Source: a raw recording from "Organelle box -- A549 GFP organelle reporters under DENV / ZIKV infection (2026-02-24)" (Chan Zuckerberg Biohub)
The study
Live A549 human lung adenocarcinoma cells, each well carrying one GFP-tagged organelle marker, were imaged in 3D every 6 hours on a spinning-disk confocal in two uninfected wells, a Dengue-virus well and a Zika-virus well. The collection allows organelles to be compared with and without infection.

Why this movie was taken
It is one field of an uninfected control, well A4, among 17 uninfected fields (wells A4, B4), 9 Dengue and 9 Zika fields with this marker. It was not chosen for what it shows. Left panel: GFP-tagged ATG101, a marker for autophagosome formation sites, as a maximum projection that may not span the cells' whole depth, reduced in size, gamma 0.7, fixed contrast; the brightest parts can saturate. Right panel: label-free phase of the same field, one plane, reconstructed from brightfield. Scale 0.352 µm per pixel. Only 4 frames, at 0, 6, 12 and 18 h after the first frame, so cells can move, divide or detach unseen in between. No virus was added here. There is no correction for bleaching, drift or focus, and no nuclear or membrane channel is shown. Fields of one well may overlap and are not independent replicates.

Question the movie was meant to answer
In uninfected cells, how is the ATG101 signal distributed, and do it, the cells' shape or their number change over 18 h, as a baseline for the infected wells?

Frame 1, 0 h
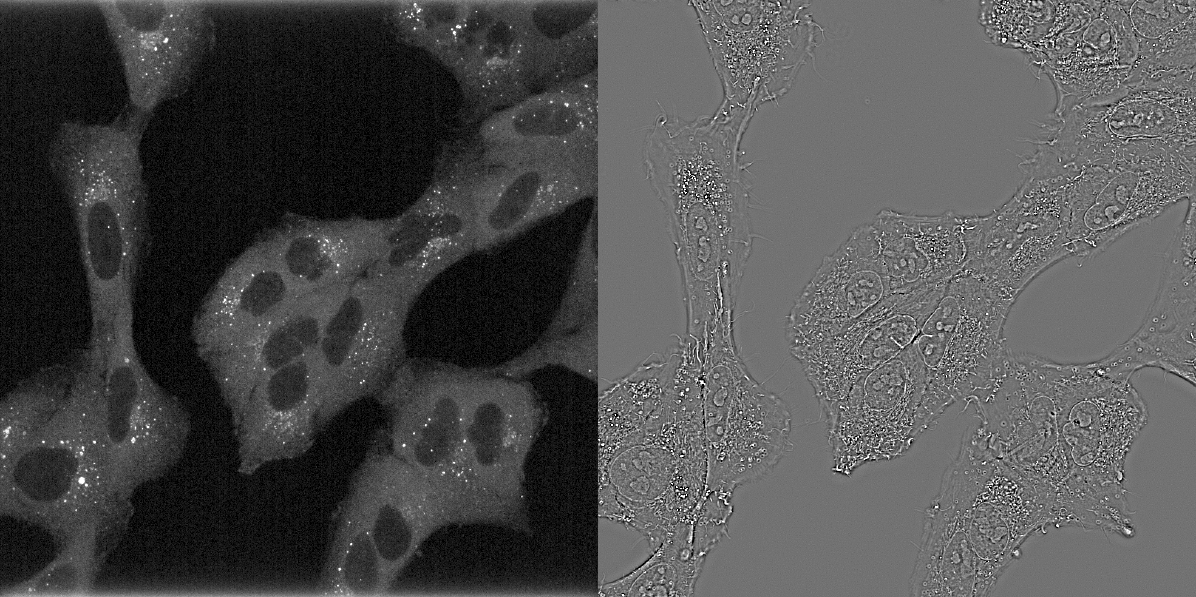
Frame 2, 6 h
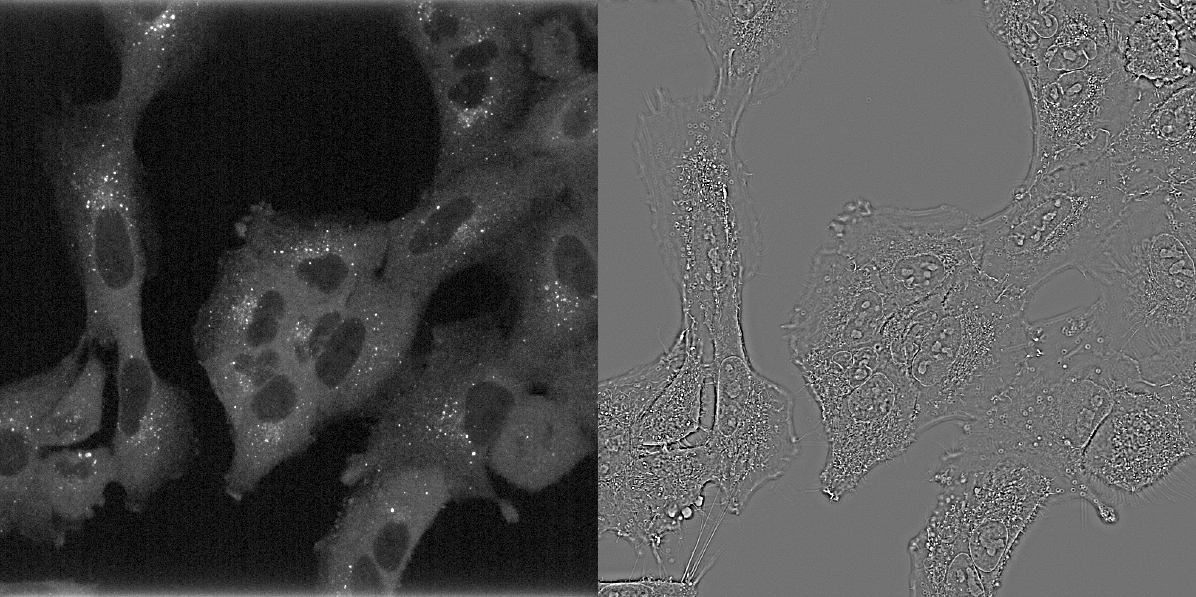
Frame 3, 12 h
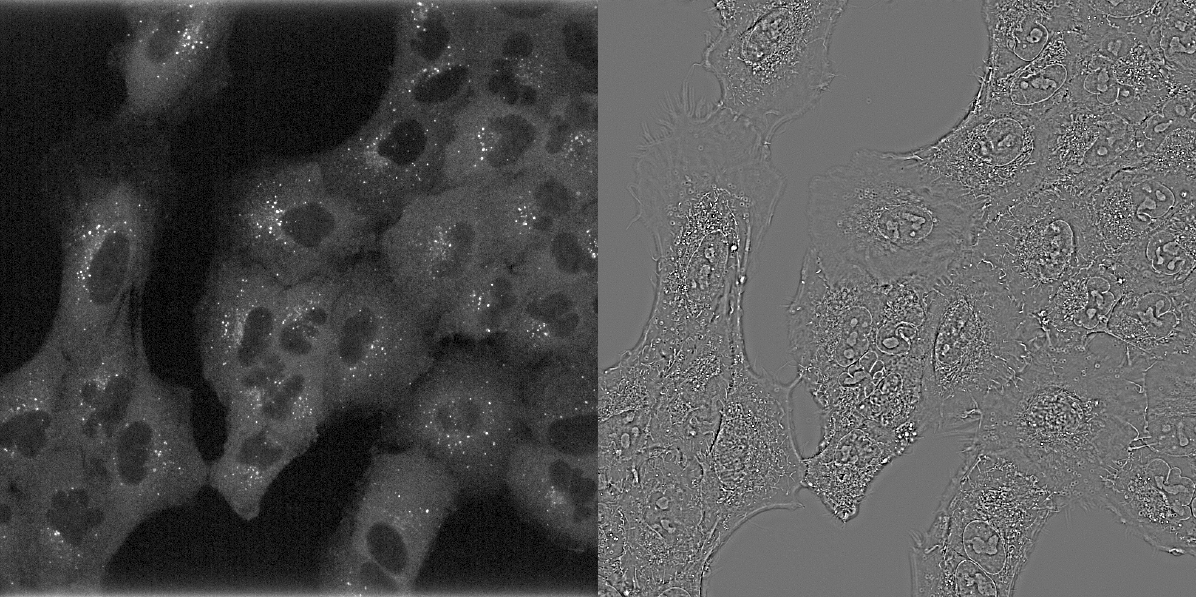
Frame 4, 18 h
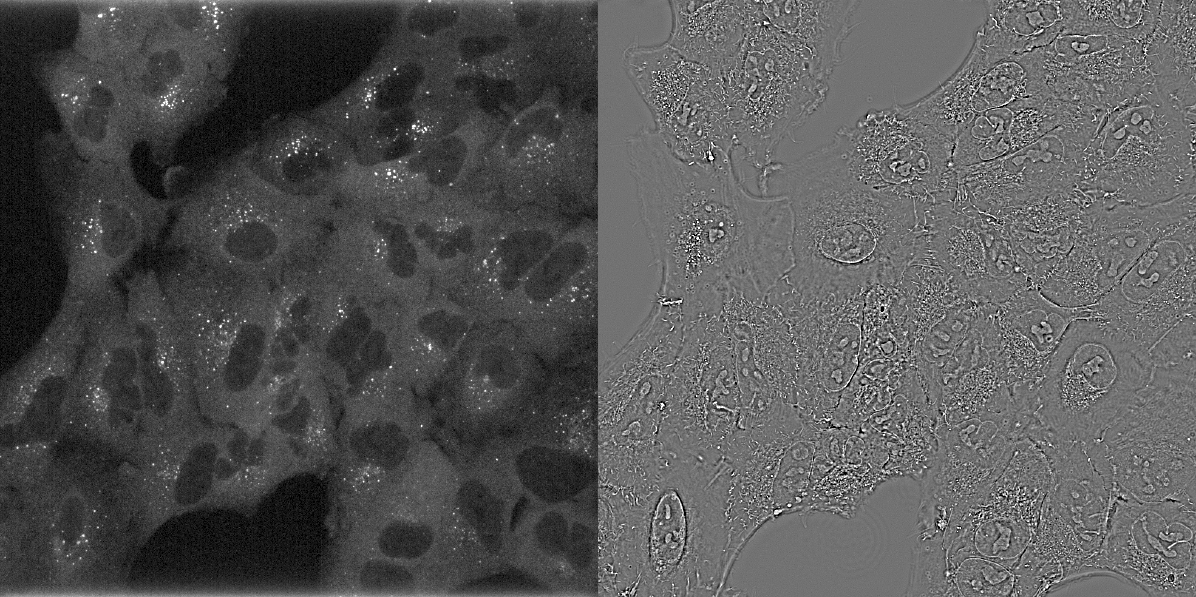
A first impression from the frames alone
Lobed or multi-piece nuclei become common in an uninfected control, and in the one probable division they are present when the daughters first appear. Seen: most nuclei at 0 h are smooth ovals, with a few lobed. At 6 h one oval nucleus in the island has been replaced by two lobed, partly segmented ones. At 12 and 18 h lobed profiles and clusters of small dark pieces remain in that area and are common elsewhere, with phase rims and nucleoli in the clearer ones. Known: normal daughters usually round up their nuclei within a few hours, whereas lagging chromosomes, cohesion or lamina defects and light damage leave lobed nuclei or micronuclei. Inference: many lobed nuclei may arise at mitotic exit and fail to round up, through repeated imaging, the engineered line, or ordinary A549 chromosomal instability. This matters because nuclear deformation in the infected wells could be wrongly credited to virus. Lineage is uncertain at 6 h sampling.

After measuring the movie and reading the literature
Some nuclei look lobed after probable division
In uninfected lung cancer cells, 133 of 253 scorable nuclei were lobed or in pieces, already 24 of 54 at the first image; 4 of 6 probable divisions gave lobed daughters, and all four lobed daughters that could be measured later became larger and smoother, while some other nuclei stayed in pieces.

Evidence against comes first. A screen for daughter-like pairs in the four uninfected fields found two probable divisions with largely smooth daughters. Together with four lobed cases found by eye, 4 of 6 probable divisions gave lobed daughters. This is not a rate: I noticed lobed cases first, the screen recovered only one of them, and no mitosis was seen directly. DNA imaging through mitosis, unexposed wells and parental cells are needed and unavailable.

The lobes themselves are real in the clear cases. Nuclei are dark in this GFP channel, and phase shows rims and nucleoli in the same places. In the main island a bilobed, not smooth oval, profile disappears between 0 and 6 h, two segmented nuclei appear, and multi-piece profiles remain to 18 h.

Lobed nuclei were common throughout. Among 253 scorable nuclei in shuffled crops, 133 were lobed or multi-piece: 44, 41, 59 and 60% at 0, 6, 12 and 18 h. The rise is weak (0 v 18 h p=0.08, repeated nuclei) and not sustained in B4_1. Their presence at 0 h argues against imaging damage as the main cause. They were also visible from the first frame in one Dengue and one Zika field, where I scored no rate.

Do they fail to round up? In the two lineages that could be measured, no. Four of four lobed daughters gained area and solidity, for example 0.872 to 0.957 over 12 h in B4_1. The main-island pieces did not resolve. Nor is division the whole story: size hardly predicts lobing, solidity across size thirds runs the other way, and one apparently undivided nucleus became indented and recovered.

Could processing cause this? Maximum projection and image reduction can merge overlapping nuclei, hide gaps or make a tilted nucleus look indented; 118 of 371 crops were unscorable. A flattening or tilting nucleus could also change area and solidity without changing its envelope, and I had no raw stack to exclude that. Single-plane phase supports the lobes in clear cases but does not settle the smoothing.

I infer ordinary A549 nuclear irregularity, partly arising at mitotic exit and partly in interphase; mechanism is untested. Smoothing of lamina folds is published for spreading cells (PMC10308086), and misshapen daughters for disturbed mitosis. Only two untreated A549 lineages are left as new. The record has no paper. The practical point is that nuclear lobing in infected wells must be compared with this high uninfected baseline.

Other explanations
1. Crowding and interphase deformation as main cause: for - fields fill up, fraction is higher at 12-18 h, an undivided nucleus changed outline; against - lobed daughters at the sparse edge of B4_1. About 20%.
2. Light damage from repeated imaging: for - somewhat higher later; against - 24/54 at 0 h, no sustained rise in B4_1, four time points, measured daughters recover. The needed unexposed wells are missing. About 5%.
3. Tag or engineered clone raising the baseline: untestable without parental A549 or other tags; compatible with the main reading.
4. Projection, overlap or vacuoles as whole explanation: phase rims and nucleoli exclude this in clear cases, but overlap may inflate counts. About 5%.
5. Virus: not needed, since wells were uninfected.

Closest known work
Nearest: PMC10308086 (opened in passages): lamina folds in rounded cells smooth as cells spread. Same folded-to-smooth direction; differs in using attachment of NIH3T3, and says nuclei are rounded just after mitosis. Left as new: only two untreated A549 lineages smoothing over 6-12 h.
PMC8730821 (opened in passages): folds vanish during spreading; not followed after division.
PMC7072206 (opened in passages): excess TPX2 gives doughnut daughter nuclei in RPE-1; induced.
PMC6548778 (opened in passages): peroxide in mitosis alters nuclear shape in HeLa; induced.
PMC8035210 (opened in passages): newborn cells with nuclear atypia tracked after CENP-E inhibition; induced.
PMC5870926 (opened in passages): lobulated nuclei on KPNA7 loss.
PMC11727787 (opened in passages): A549 nuclear area and lamins; no lobulation baseline in passages read.
PMC5180086 (abstract only): Zika and mitosis abnormalities in neural progenitors.
Ten searches found no spontaneous time course in A549; absence is weak evidence.

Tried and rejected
Automated solidity over all fields: merged neighbours and gaps contaminate it. Size as a proxy for nuclear age: no significant relation, and solidity ran the opposite way. Pair screen for unbiased divisions: insensitive (1 of 4 known), but it found two smooth-daughter cases. Several contours in a check (main island, strip, left cell, dark2 at 6 h) leaked or failed and were discarded. Rate comparison with infected wells not made: no blinded scoring there, and Zika field 5 at 18 h has extra round dark bodies that may be vacuoles. Cannot be run here: DNA or lamin stain, minute-scale imaging, unexposed wells, parental line.

